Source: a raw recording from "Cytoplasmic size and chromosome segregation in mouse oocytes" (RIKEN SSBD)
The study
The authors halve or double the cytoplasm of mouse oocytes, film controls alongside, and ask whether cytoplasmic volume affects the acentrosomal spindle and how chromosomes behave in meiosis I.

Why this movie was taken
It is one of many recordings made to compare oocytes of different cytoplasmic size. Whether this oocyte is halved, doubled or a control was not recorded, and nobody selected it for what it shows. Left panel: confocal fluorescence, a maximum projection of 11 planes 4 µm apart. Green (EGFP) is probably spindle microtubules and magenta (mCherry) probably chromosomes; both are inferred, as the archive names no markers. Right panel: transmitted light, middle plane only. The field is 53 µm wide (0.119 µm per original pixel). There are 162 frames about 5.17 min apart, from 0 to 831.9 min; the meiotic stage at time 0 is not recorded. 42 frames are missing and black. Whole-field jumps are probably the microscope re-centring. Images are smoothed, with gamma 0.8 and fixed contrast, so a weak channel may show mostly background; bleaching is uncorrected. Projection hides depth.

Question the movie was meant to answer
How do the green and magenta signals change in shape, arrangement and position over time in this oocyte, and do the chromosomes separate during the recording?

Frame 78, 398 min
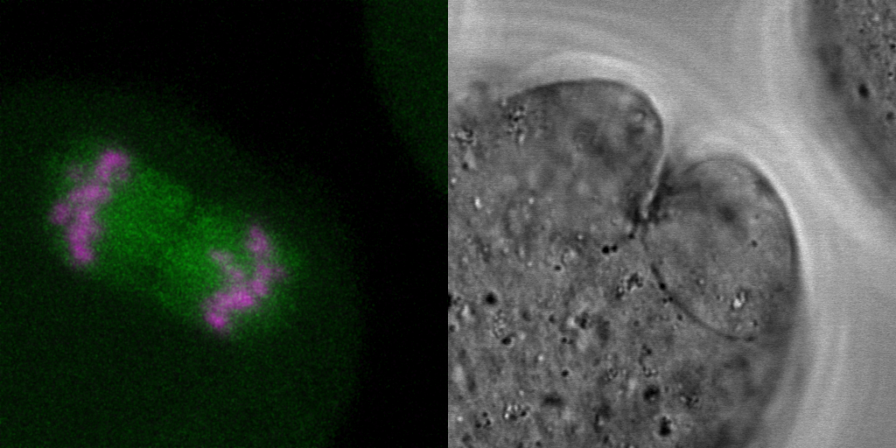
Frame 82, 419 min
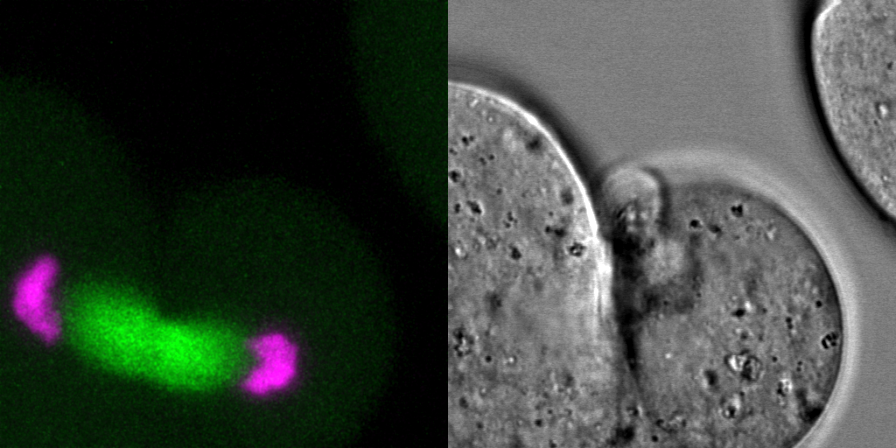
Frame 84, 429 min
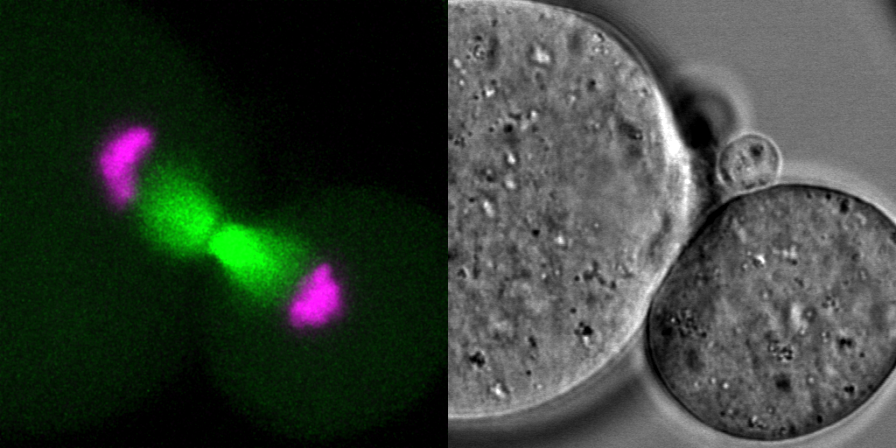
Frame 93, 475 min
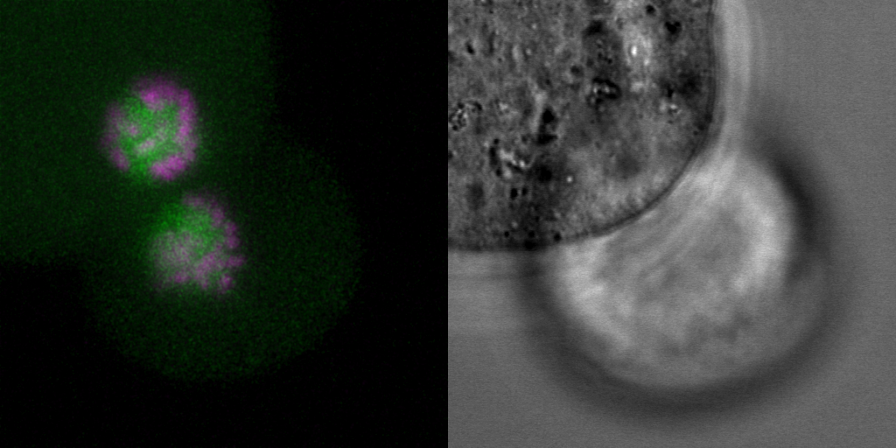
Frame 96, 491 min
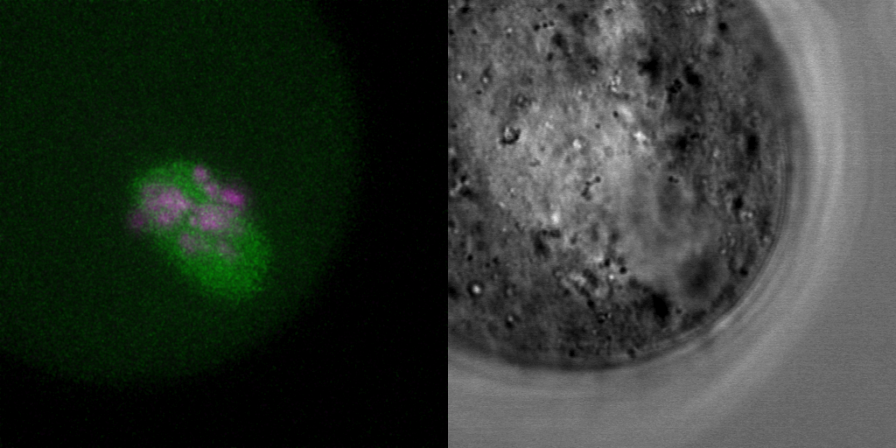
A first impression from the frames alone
Two compartments of unequal volume build microtubule balls of similar projected size at the same time. Seen: at 475 min the oocyte and the lobe it cut off each hold a roughly 11 µm microtubule ball with separate chromosomes at its margin, although the lobe was only about 30 µm across against about 54 µm for the oocyte. Known: spindle size can scale with cytoplasmic volume, which is the subject of this study. Inference: one division has given each compartment a chromosome set and inherited cytoplasm, so it is a built-in test of volume scaling. Equal balls would suggest that early assembly is set by chromosomes or by inherited central-spindle tubulin, with volume acting later. Only one frame shows both clearly, and the lobe's ball then leaves the imaged depth.

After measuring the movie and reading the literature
Unequal sister cells start similar-sized second spindles
In three of three mouse oocytes where it could be measured, the oocyte and its much smaller sister cell began their second spindles as microtubule balls of broadly similar projected outline, far closer in size than their roughly three- to nine-fold difference in cell volume, although the smaller cell's ball was usually dimmer.

What is not tested comes first. These movies are projections, so ball volume was not measured, and nothing was cut, bleached or altered, so the cause is inferred.

The first meiotic division of a mouse oocyte usually throws off a tiny polar body. Here it cut off a lobe about 30 µm wide from an oocyte about 54-56 µm wide, a five- to six-fold volume difference. At 475 min each cell holds a microtubule ball with separate chromosomes around its edge, the usual look of early spindle assembly.

The outlines are similar: 8.4 and 9.1 µm at each ball's own half-maximum, 10.5 and 10.1 µm at one fixed threshold. The lobe was already leaving the imaged depth, so this single frame is weak. Two other oocytes add frames. In 2014_3_19_L20, at a volume ratio of about 7-9, half-maximum area ratios are 1.00, 1.14 and 0.99. In 2014_3_19_L36, at about 3.3, they scatter around 1 after a lower first frame. Thus 3 of 3 measurable oocytes show balls that are far from proportional to cell volume. A simulation of the projection shows that blur could not disguise a proportional difference, but the 4 µm plane spacing could hide a weak one.

One measure goes against equality. At fixed threshold 60 the lobe's ball is smaller in 8 of 8 frames, at 0.60 to 0.93. Depth explains part of this, because the lobe's chromosome signal also falls in the main movie and 3_19_L20. It does not explain L36 frame 160, where the chromosome ratio is 1.13 and the green ratio 0.74. Volume may therefore act early on microtubule amount, while the outline is still alike.

L36 bears on the cause. Its central spindle had faded to nothing above threshold by frames 153 and 155, and fresh microtubules then rose on both chromosome masses at frames 158-159. In that one oocyte visible inherited microtubules were not needed. Those two empty frames, with bright compact chromosomes, also argue against magenta leaking into green. In the other two, half-spindles turn into balls, and soluble inherited factors remain possible. Chromosome-driven assembly at a shared concentration is the likeliest reading, at about even odds.

Timing is close but not exact: in 3_19_L20 oocyte chromosomes spread two or three frames before the lobe's.

The source record and abstract do not mention this; the paper could not be opened. The nearest paper opened, PMC4728387, already argues that components rather than volume set meiotic spindle size. What remains new is the live sister-cell comparison at the first ball stage. Unprojected stacks would decide it.

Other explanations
1. Weak volume scaling, mostly in microtubule amount (about 0.3). For: the fixed-threshold result in 8 of 8 frames; in L36 the chromosome signal ratio is 1.13 at frame 160 while green is 0.74, so depth loss does not explain that frame; plane position alone can hide an area difference of about 20%. Against: 3_19_L20 frame 101, the earliest clean frame, gives 1.00 at own half-maximum and 0.93-0.94 at every fixed threshold.
2. Inherited central-spindle material (about 0.15). For: the anaphase spindle splits 777k oocyte, 735k lobe at main frame 84, more than either later ball, and half-spindles turn into balls in main and 3_19_L20 (2 of 3). Against: the split becomes 281k and 518k at main frame 90 and 369k and 522k at 3_19_L20 frame 99, without a matching lobe excess; L36 lost its polymer first. Soluble inherited factors are not excluded.
3. Cytoplasm shared through the bridge (about 0.05). Equal cytoplasmic green fits, but it would follow from division of one cytoplasm anyway. Green at the neck is only 1.9 µm wide at main frame 90. Untested.
Synchrony is approximate: in 3_19_L20 oocyte chromosomes spread at frames 98-99, the lobe's about 101-102.

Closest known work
Nearest opened: PMC4728387 (passages read). Mouse-pig germinal vesicle transfer; concludes that ooplasmic components, not volume, set meiotic spindle size. Same: no simple dependence on volume. Differs: between species, fixed, mature spindles. What is left as new: a live comparison of the first ball stage in two unequal sister cells of one division, in three oocytes.
PMC4074394 (passages read): DMSO gives mouse oocytes with large polar bodies or 2-cell-like MII oocytes; both halves extrude second polar bodies after ICSI. Same: both products stay meiotically competent. Differs: no spindle size or live ball stage in the passages read.
PMC3256179 (passages read): raised cAMP gives two similar-sized daughters in meiosis I. No second-spindle comparison in passages read.
PMC4757572 (passages read): nuclear to cytoplasmic ratio and mouse embryo spindle length; mitosis.
PMC8774166 (review, passages read): in large embryos spindle size reaches an upper limit and does not scale with cell size.
PMC7253481 (opened at the abstract and introduction): meiosis II cytoplasm supports kinetochore-independent bipolarization; no sister comparison in what was read.
PMC3413348: tried, not in the collection.

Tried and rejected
A later comparison in 3_19_L20 did not support lasting equality and could not be trusted either way. At frame 106 own-half-maximum areas are lobe 147, oocyte 127 µm², but the lobe spindle is stretched to 23.8 x 8.2 µm; fixed threshold 40 gives 141 and 177. At frame 108 the lobe is 69-75 against 127 µm² by half-maximum and 72 against 179 at threshold 40. The lobe is dim, leaving the field and perhaps seen at another angle. At 104-105 the balls overlap.
A ratio of 2.28 at 3_19_L20 frame 103 (30% cut-off), and ratios of exactly 1.00 at fixed threshold 40 in 3_19_L20 frame 103 and L36 frames 158-159, are merged masks, rejected. High cut-offs at 3_19_L20 frame 102 give 1.31 and 1.46, opposite to the fixed-threshold result; not used.
Half-maximum masks at 3_19_L20 frames 97-99 still include half-spindles. L36 frame 162 (fixed threshold 60: 65 and 29 µm²) has the lobe partly away from the field centre and was not used for the ratio, but it also points to a smaller lobe ball.
Treatment status could not be assigned.

